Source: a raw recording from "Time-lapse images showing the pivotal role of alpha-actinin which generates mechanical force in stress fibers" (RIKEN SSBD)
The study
The authors express in mouse C2C12 myoblasts either an shRNA against all four isoforms of the actin crosslinker alpha-actinin (a knockdown) or a non-targeting control shRNA. The collection holds confocal time-lapse of myosin IIA and actin in stress fibers, FRAP of GFP-actin, and phase-contrast migration movies on glass or soft gel.

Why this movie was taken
It is one of several single-cell migration recordings made to compare control and knockdown cells on stiff and soft surfaces. This one shows live control cells (non-targeting shRNA), seeded sparsely on a fibronectin-coated 2.3 kPa polyacrylamide gel and grown overnight. Grey is phase contrast (37 C, 5% CO2); there is no fluorescence. Single panel, 25 frames, 10 min apart, 0 to 240 min; 0.441 µm per pixel, field 353 x 265 µm. No stimulus or drug is recorded. Seven focal planes 2 µm apart were taken; the sharpest overall is shown throughout, so parts of cells can be out of focus. Contrast is fixed, bright halos can clip, and drift and background are uncorrected. Field-wide brightness changes are probably instrumental; stationary blurred rings or shading are probably out-of-focus material or optics.

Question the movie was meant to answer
How do control myoblasts move and change shape on a soft gel over 4 hours?

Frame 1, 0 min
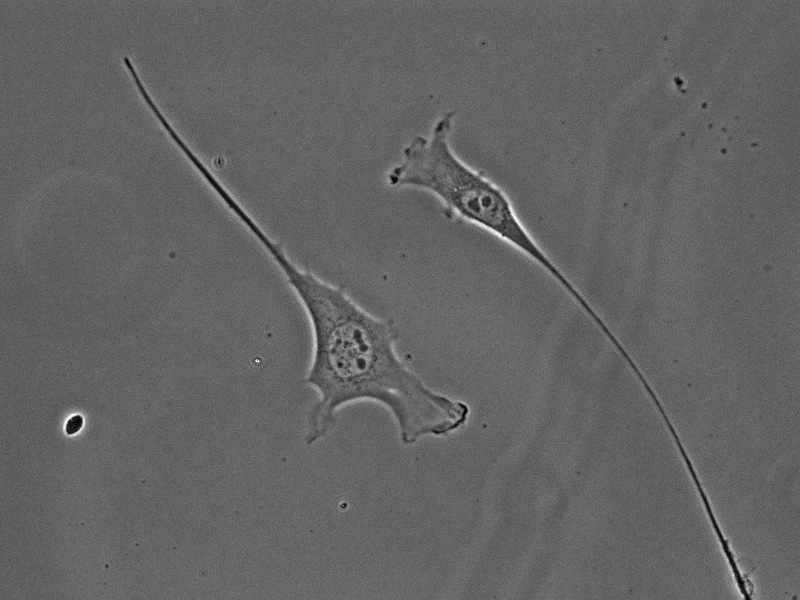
These are two control C2C12 myoblasts, muscle precursor cells that crawl singly before they fuse, here with alpha-actinin still present. In migrating cells generally, actin polymerization pushes out a thin lamellipodium, integrins grip the fibronectin beneath it, and myosin II pulls on alpha-actinin-crosslinked actin bundles to bring the body forward and peel off the rear. A 2.3 kPa gel yields under that pull, so adhesions and stress fibers usually mature less than on glass. The movie asks how well these cells stay polarized, advance and retract their rear on such a surface.

Both cells are already strongly polarized, in roughly opposite directions. Each has a broad, flat end with dark, probably ruffled or folded margins, a body holding a nucleus with dense nucleoli, and one thin process, about 120 µm long in one cell and at least 170 µm in the other, where it leaves the field. These processes are probably trailing tails, still anchored while the body moved on, though a single frame cannot exclude extending protrusions. Smooth concave edges between the tips of the broad ends suggest membrane and cortex under tension between adhesions. The first cell's front is split into two lobes, perhaps competing for direction.

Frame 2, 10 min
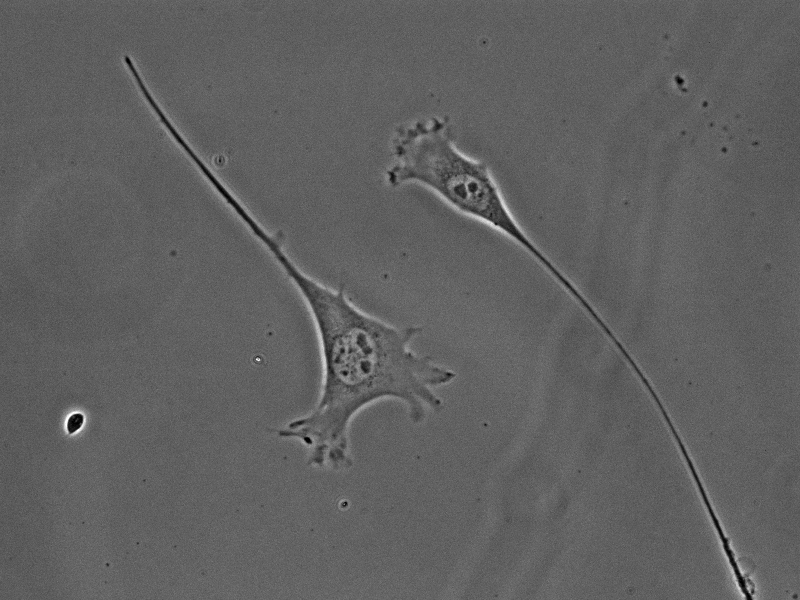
The two cells are in different phases of the crawling cycle. The smaller cell brings its body up behind an already anchored front: its nucleus moves roughly 9 µm forward while one front corner stays put. Its upper horn gives way to a broader, scalloped, ruffled edge, suggesting that actin assembly is renewing the front while myosin II probably pulls the body forward. Movement away from its long process supports calling that process a trailing tail.

The larger cell's nucleus advances only about 3 µm, because the cell is redistributing its front. The lobe with the dark folded margin draws back into separate pointed fingers, as if the membrane collapsed between surviving adhesions, while the opposite, formerly slender lobe widens and extends several tips. This fits the competition guessed at earlier, with the balance shifting to the new lobe. Its tail tip has not moved, so the rear is still anchored and not yet retracting.

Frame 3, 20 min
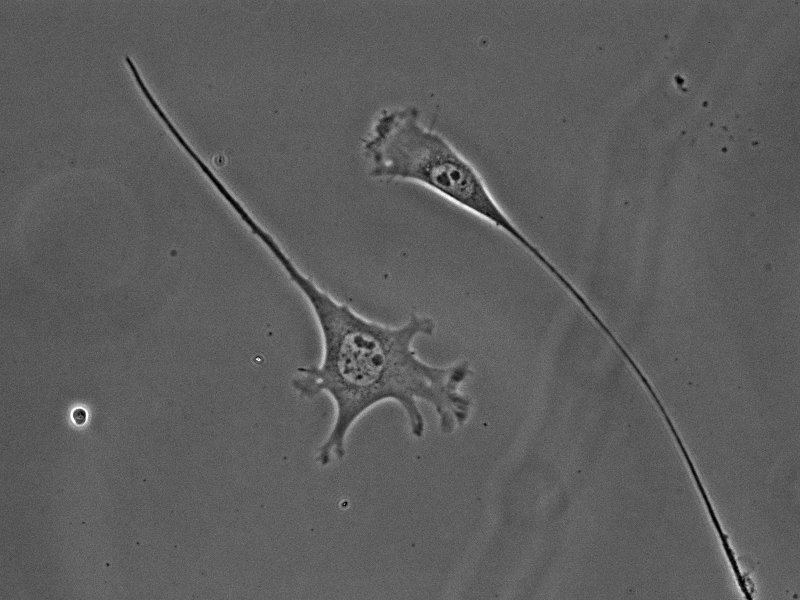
The larger cell is settling its front in favour of the lobe farthest from its tail. That lobe advances roughly 8 µm and broadens from pointed fingers into dark, folded ends, while a tip beside it also widens, suggesting renewed actin assembly and ruffling. The losing lobe shrinks to a slender, forked process, probably as adhesions fail and the cortex contracts around those that remain. A new protrusion with a thin spike has appeared beside the nucleus on a formerly smooth edge, so protrusive activity is not confined to one front. It could instead be a displaced finger of the losing lobe; the 10 min gap cannot settle this. The nucleus shifts only about 3 µm and the tail tip stays anchored, so most of the work is still reshaping.

The smaller cell now advances front and body together: its ruffled edge gains about 10 µm and its nucleus about 8 µm. The front corner that had held still has been replaced by an edge farther forward, so its anchorage there was transient.

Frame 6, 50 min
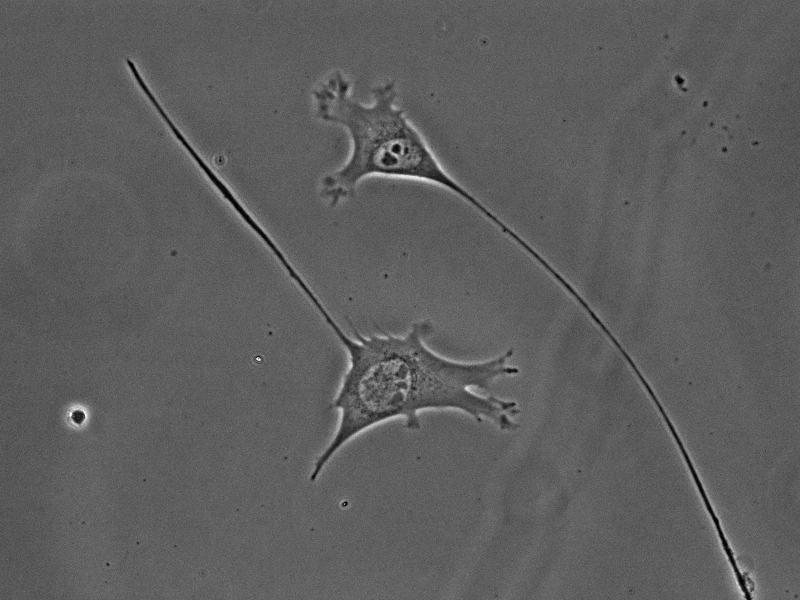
Both cells now crawl by advancing the front and body while the rear stays anchored, so their tails lengthen. The larger cell has moved past mainly reshaping: its nucleus advances about 15 µm in 30 min and its dominant front about 20 µm. Its tail tip barely shifts while the neck is drawn forward, stretching the tail from about 125 to 160 µm. Myosin II pull is probably moving the body without breaking rear adhesion.

My 20 min reading of the losing lobe was too simple: it re-spread a ruffled end at 30 min, then tapered to a slender spike left behind by the body, probably becoming a second trailing anchor. The small protrusion beside the nucleus proved short-lived. Fine spikes near the tail base may be retraction fibres.

The smaller cell's nucleus moves faster, about 27 µm at a steady 9 µm per 10 min, even as its single front splits into ruffled lobes separated by a tense, concave edge. Splitting the front therefore has not slowed it so far.

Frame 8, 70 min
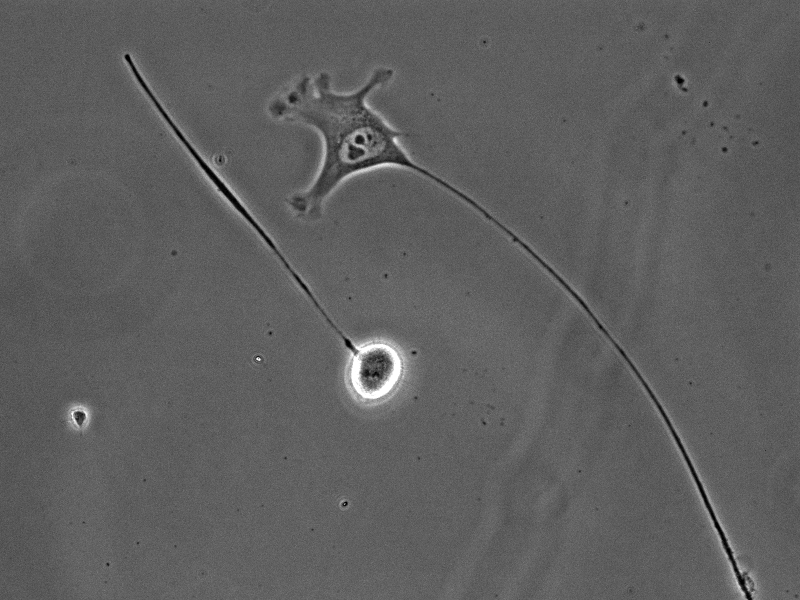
The larger cell has stopped crawling and is rounding up, most likely to enter mitosis. Within 10 min it pulls in its dominant front by more than 40 µm, leaving fine retraction fibres, and its clear nuclear outline is lost; by 70 min it is a tall sphere about 25 µm across, ringed by the bright halo of a thick cell. About a dozen tiny dots now lie in the front's vacated footprint, grouped along its former fingers. They are probably membrane left by broken retraction fibres, which in other cells bead into small vesicles within minutes (PMC11473597), though nothing here labels membrane.

In dividing cells generally, Cdk1 activity dismantles focal adhesions (PMC9106588) while RhoA and myosin II stiffen the cortex and osmotic pressure swells the cell. The coarse nuclear texture at 50 min may have been early chromosome condensation. Stress detachment remains possible, but no blebbing is visible. The spike I took for a second trailing anchor has gone, yet the long tail still holds at its tip, thinning near the body while its middle thickens.

The smaller cell keeps its pace, its nucleus moving about 16 µm in 20 min as three arms spread around tense concave edges, so the neighbour's collapse is not a field-wide disturbance.

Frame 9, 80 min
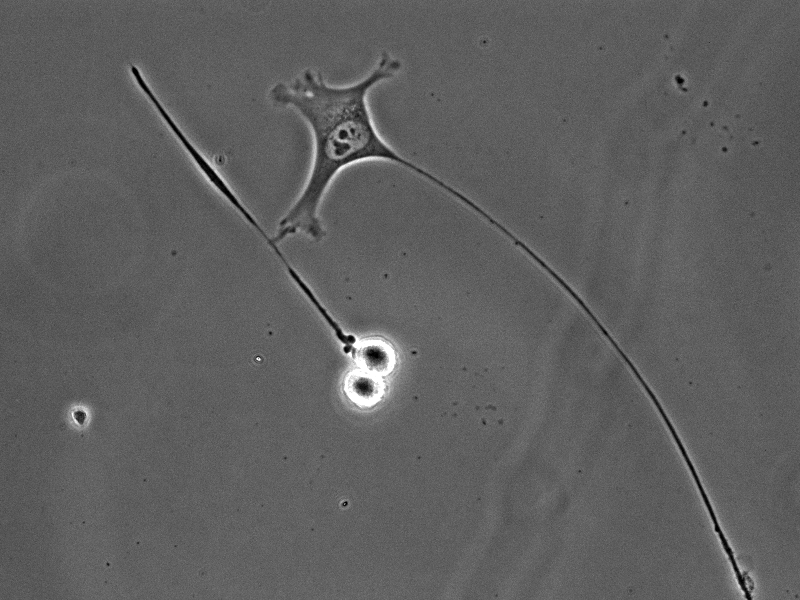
The larger cell has divided, confirming that its rounding was mitotic and making stress detachment untenable. Within 10 min the single sphere becomes two similar spheres with centres about 14 µm apart, separated by a deep cleft. In animal cells generally, the anaphase spindle activates RhoA at the equator, where an actin–myosin II ring tightens, with alpha-actinin among its crosslinkers. The furrow is far advanced, but a fine bridge could still join the daughters. The pair's axis lies about 60° off the anchored tail but within roughly 15° of the shorter spike withdrawn during rounding. In HeLa cells the spindle turns toward the retracting edge (PMC4910015); one division cannot test that here.

The mother's tail meets the daughter nearer to it, which may inherit it. Its tip has slid about 6 µm toward the daughters, so the rear anchor is beginning to yield. Dark beads at its base and thickening beside them suggest cytoplasm being redistributed, perhaps by blebbing or tail contraction.

The smaller cell's nucleus keeps its pace, about 8 µm, while its lower arm extends 15–20 µm and a ruffled tip reaches the tail's thinnest stretch. They appear to touch, though overlap at different heights is possible.

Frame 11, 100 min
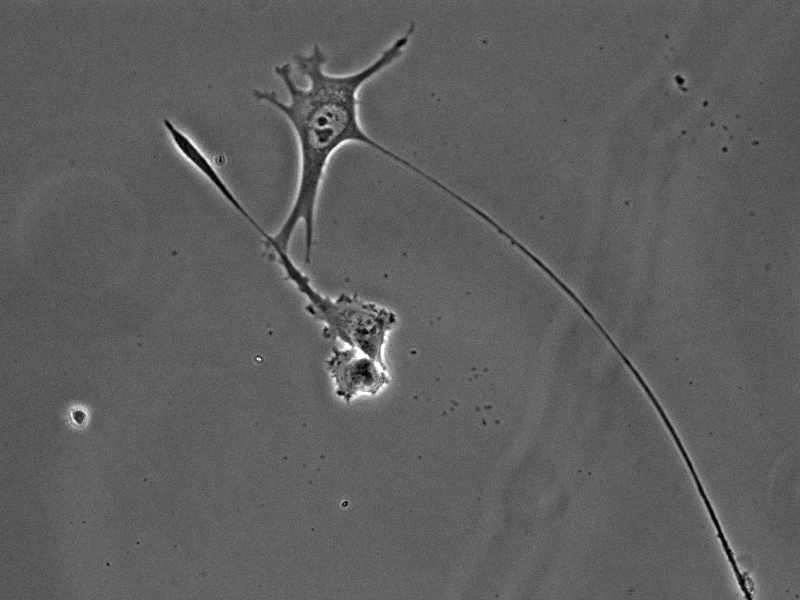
The two daughters are leaving mitosis and re-adhering, but not in step. The daughter joined to the mother's tail flattens first, losing its tall bright halo and putting out small protrusions by 90 min while its sister is still round. By 100 min both have ruffled, spiky margins, and the tail base broadens into the first daughter, supporting its inheritance of the tail. In exiting cells generally, falling Cdk1 activity lets integrin adhesions and Rac-driven actin assembly return; residual tail adhesion probably gave this daughter a head start. The two still meet at a narrow junction, so abscission cannot be judged.

The tail's rear anchor has now given way: its tip slides about 10 µm, then 17 µm, toward the daughters as its distal part shortens and thickens, probably by actomyosin contraction.

The smaller cell slows, its nucleus moving about 11 µm in 20 min. One arm extends nearly 20 µm, while the arm at the tail stays put and narrows, suggesting opposing traction among its arms.

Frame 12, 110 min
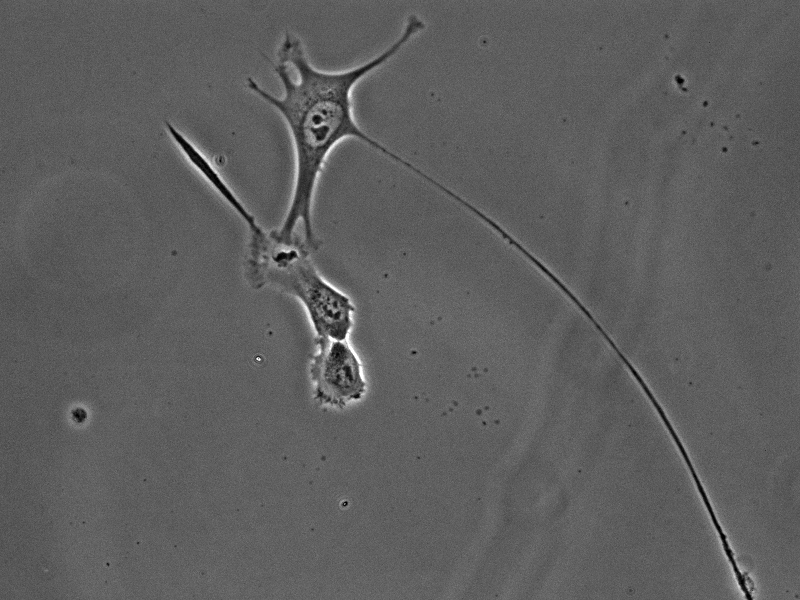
The daughter that inherited the tail has turned its rear into a front. A broad ruffled lamella about 25 µm wide now spreads where the thin tail left its body, and its nucleus follows by roughly 18 µm, opposite to the mother's direction of travel. Rac-driven actin assembly has probably taken hold along the tail's existing adhesions, giving myosin II something to pull against. The dark fold on the lamella may be a thick ruffle or bunched tail cytoplasm. Several nucleoli now stand out in a clearer nucleus, as expected of return to interphase.

The sister also spreads, with spikes and ruffles at its far end, but tapers to the narrow junction, which shifts about 13 µm with the first daughter. The two therefore probably remain linked. The tail tip has nearly stopped, so its release is stepwise rather than complete.

The smaller cell's nucleus moves only about 3 µm. Its lower arm's longer prong shortens and forms a small foot at the new lamella; contact or balanced traction among its arms could be stalling it.

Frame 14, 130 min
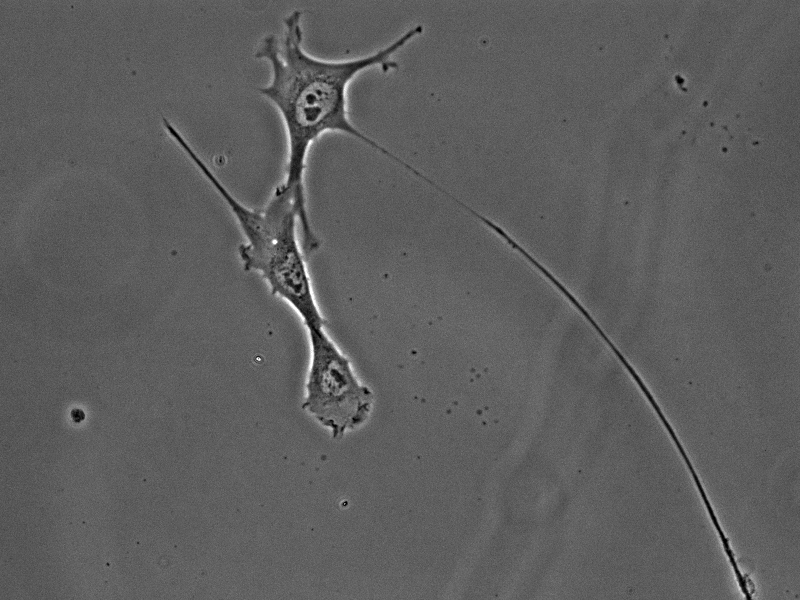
The two daughters are now crawling apart as separately polarized interphase cells, each with its front facing away from its sister. Their nuclei go from about 27 to 50 µm apart. The tail-inheriting daughter does most of the travelling, its nucleus moving about 24 µm, while the sister's shifts only 4–5 µm behind a fan-shaped ruffled front that gains about 12 µm. Both taper to a narrow junction, probably a midbody bridge under traction; simple cell contact is still possible.

The inherited tail now holds at its tip but thins as its base widens into the lamella, so its contents are probably flowing back into the advancing daughter. The dark fold has gone and a small bright spot lies there, perhaps a macropinosome.

The daughter's lamella advances about 20 µm along the smaller cell's lower arm, probably overlapping it. That cell inches away, its nucleus moving 9 µm in 20 min, so contact has not halted it. The arm narrows while its foot stays anchored, and its long tail thins sharply near the body, suggesting stretching against a held rear.

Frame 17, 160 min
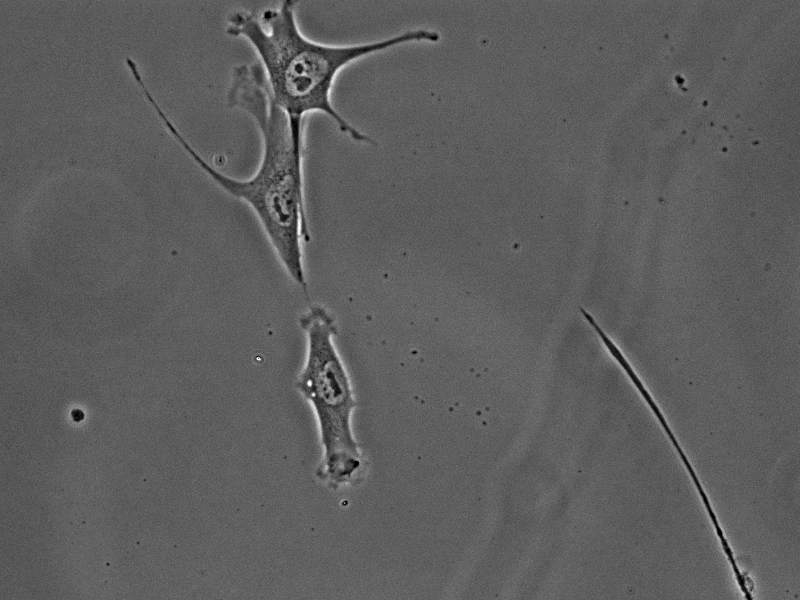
One thin link has snapped and another is parting. The smaller cell's stretched tail has broken at its narrowest stretch by 140 min, leaving a long remnant whose free end then retracts 18–20 µm per 10 min. So steady a rate favours residual actomyosin contraction toward a still-attached far end over simple elastic recoil, though force is not reported here. The cell has shed its rear rather than peeled it off, yet gains no speed: its nucleus moves about 13 µm in 30 min, so the lost tail was probably not the main brake. A new spike grows from the corner where the tail tore away.

The daughters' junction thins to a thread by 150 min and is parted or nearly so by 160, 70–90 min after furrowing. In other cells daughter traction thins the bridge, while ESCRT proteins usually make the cut (PMC9730121). The sister promptly ruffles its former rear while its old front folds, leaving its nucleus nearly stationary between two active ends.

The tail-inheriting daughter travels about 33 µm, its ruffled lamella passing alongside the smaller cell. Its drained tail becomes a protruding arm: the tip forms a small foot, advances about 30 µm and stops within 2 µm of the mother's old tail anchor. Faint dots on that vacated track darken before it arrives, so the arm is probably following fibres or adhesive traces left there.

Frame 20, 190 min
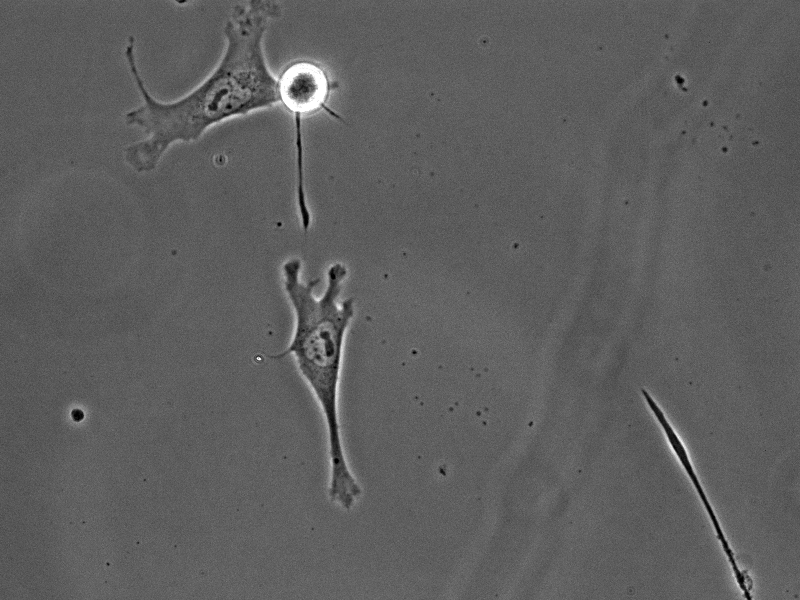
The smaller cell has now rounded up, most likely to enter mitosis, about two hours after its neighbour. By 180 min its arms thin and its nucleus turns coarse, with less distinct nucleoli, probably condensing chromosomes; by 190 min it is a bright sphere about 24 µm across. Its long side arm collapses, but the lower arm stays anchored at its tip, another incomplete release. Pre-mitotic adhesion loss may therefore have contributed to the slowing I attributed to contact or opposing arms.

The tail-inheriting daughter, freed from its bridge, retracts its rear corner about 40 µm in 10 min. Its nucleus travels about 43 µm by 180 min, then slows as a new lamella spreads from the base of the inherited arm. At 180 min its margins show on both sides of the neighbour's arm, supporting overlap.

The sister has reversed: its nucleus moves about 18 µm behind a lobed former rear, while its old front narrows into a tail with a ruffled foot. The shed remnant still shortens, but more slowly, by about 12 µm per 10 min at the end.

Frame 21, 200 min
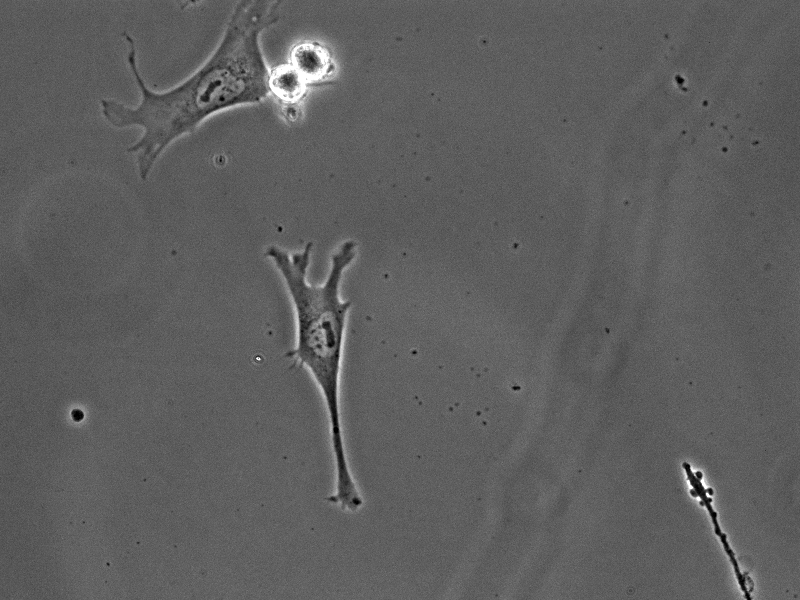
The smaller cell has divided, confirming that its rounding was mitotic. The single sphere is now two, with centres about 14 µm apart and a deep cleft between them; a fine bridge could remain. Its lower arm, still about 50 µm long at 190 min, has vanished, leaving a small knob against one daughter, so the anchor gave way during division and the arm was probably reeled in by cortical contraction. The knob and smaller bumps may be blebs, which commonly relieve cortical pressure in cytokinesis.

The shed remnant's slowing did not last: its free end recoils about 38 µm and the fragment turns beaded, with round blebs near that end. Actomyosin contraction with membrane detaching from cortex is likely, perhaps because this nucleus-free fragment is failing.

The earlier daughters barely advance, their nuclei moving about 4 µm. The sister extends two arms 11–13 µm in diverging directions while its tail foot holds; the tail-inheriting daughter extends one lobe as another collapses to a point, so divided fronts probably limit net travel.

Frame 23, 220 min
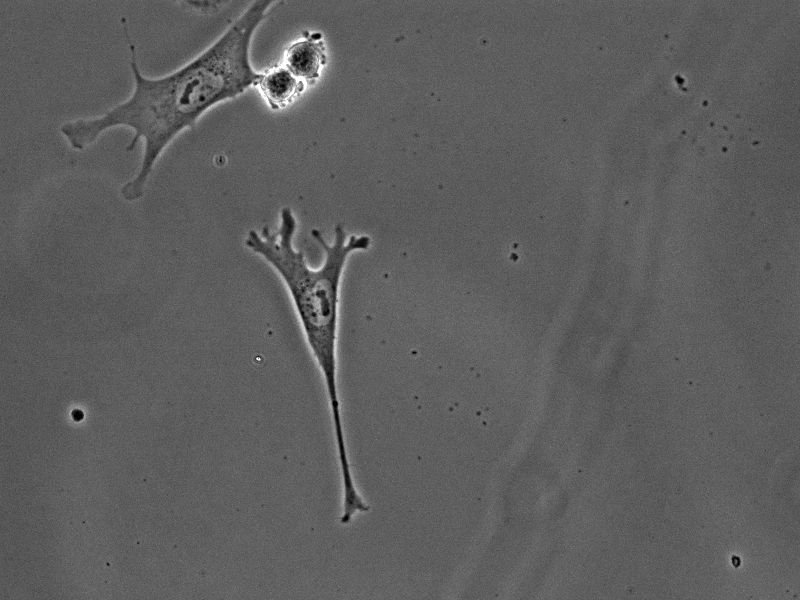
The first division's sister daughter has resumed directed crawling without settling on one front. Its nucleus moves about 14 µm while the tail foot barely shifts, so the tail stretches and thins. Its two arms branch into finger-like, dark-tipped protrusions around a tense concave edge, so a divided front did not limit its travel here as I suggested. Myosin II is probably pulling the body toward both arms against a held rear.

The tail-inheriting daughter's nucleus moves about 8 µm. One lobe extends roughly 20 µm, and the collapsed point regrows into a small foot, while a side process thins to a beaded, retraction-fibre-like thread.

The newest daughters remain round but lose some halo, with small bumps that may be blebs. Their slower spreading fits the idea that retained tail adhesion sped the earlier daughter. The knob is gone by 210 min, probably reabsorbed.

The shed remnant leaves only a compact speck by 210 min; it collapsed or recoiled out of view, and its fate cannot be told.

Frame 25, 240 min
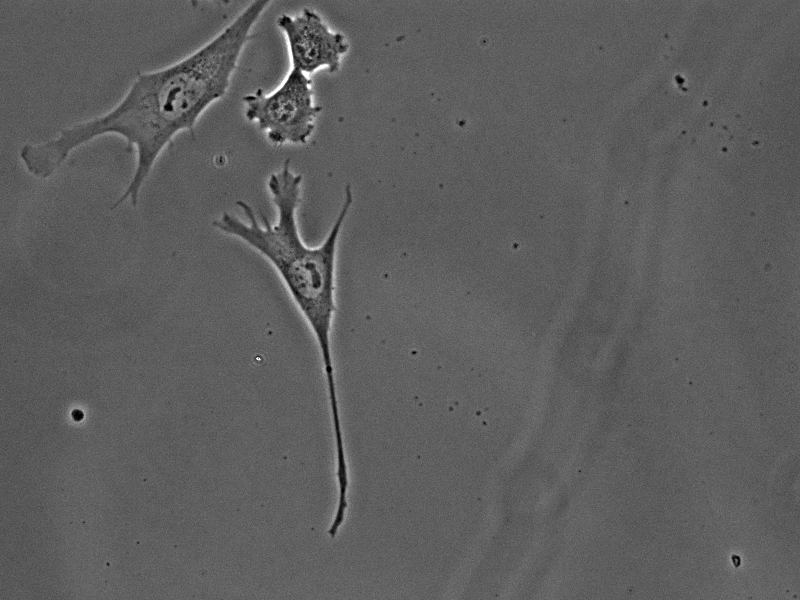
The newest daughters are now re-adhering and moving apart. By 230 min the lower one flattens behind short spikes and ruffles, and by 240 min both are spread with distinct nucleoli, as expected of returning integrin adhesion and interphase. Their centres part from about 15 to 28 µm, leaving a narrow junction that probably still holds the midbody bridge. They took roughly 30–40 min to spread, against 10–20 min for the earlier pair, consistent with a tail-adhesion head start but only one comparison.

The first division's sister advances about 12 µm. Its middle arm gains about 20 µm and opens into a fan, while another narrows to a spike, so one front may be winning. Its tail stretches, yet the foot tapers and the tip pushes about 9 µm rearward, so that end is not merely a passive anchor.

The tail-inheriting daughter moves about 9 µm behind a lobe gaining 20 µm. Its other foot spreads, then collapses to a forked spike, and its corner releases from the newest daughters. These control cells thus keep crawling between divisions, but with repeatedly rebuilt fronts, changes of direction and intermittent rear release.

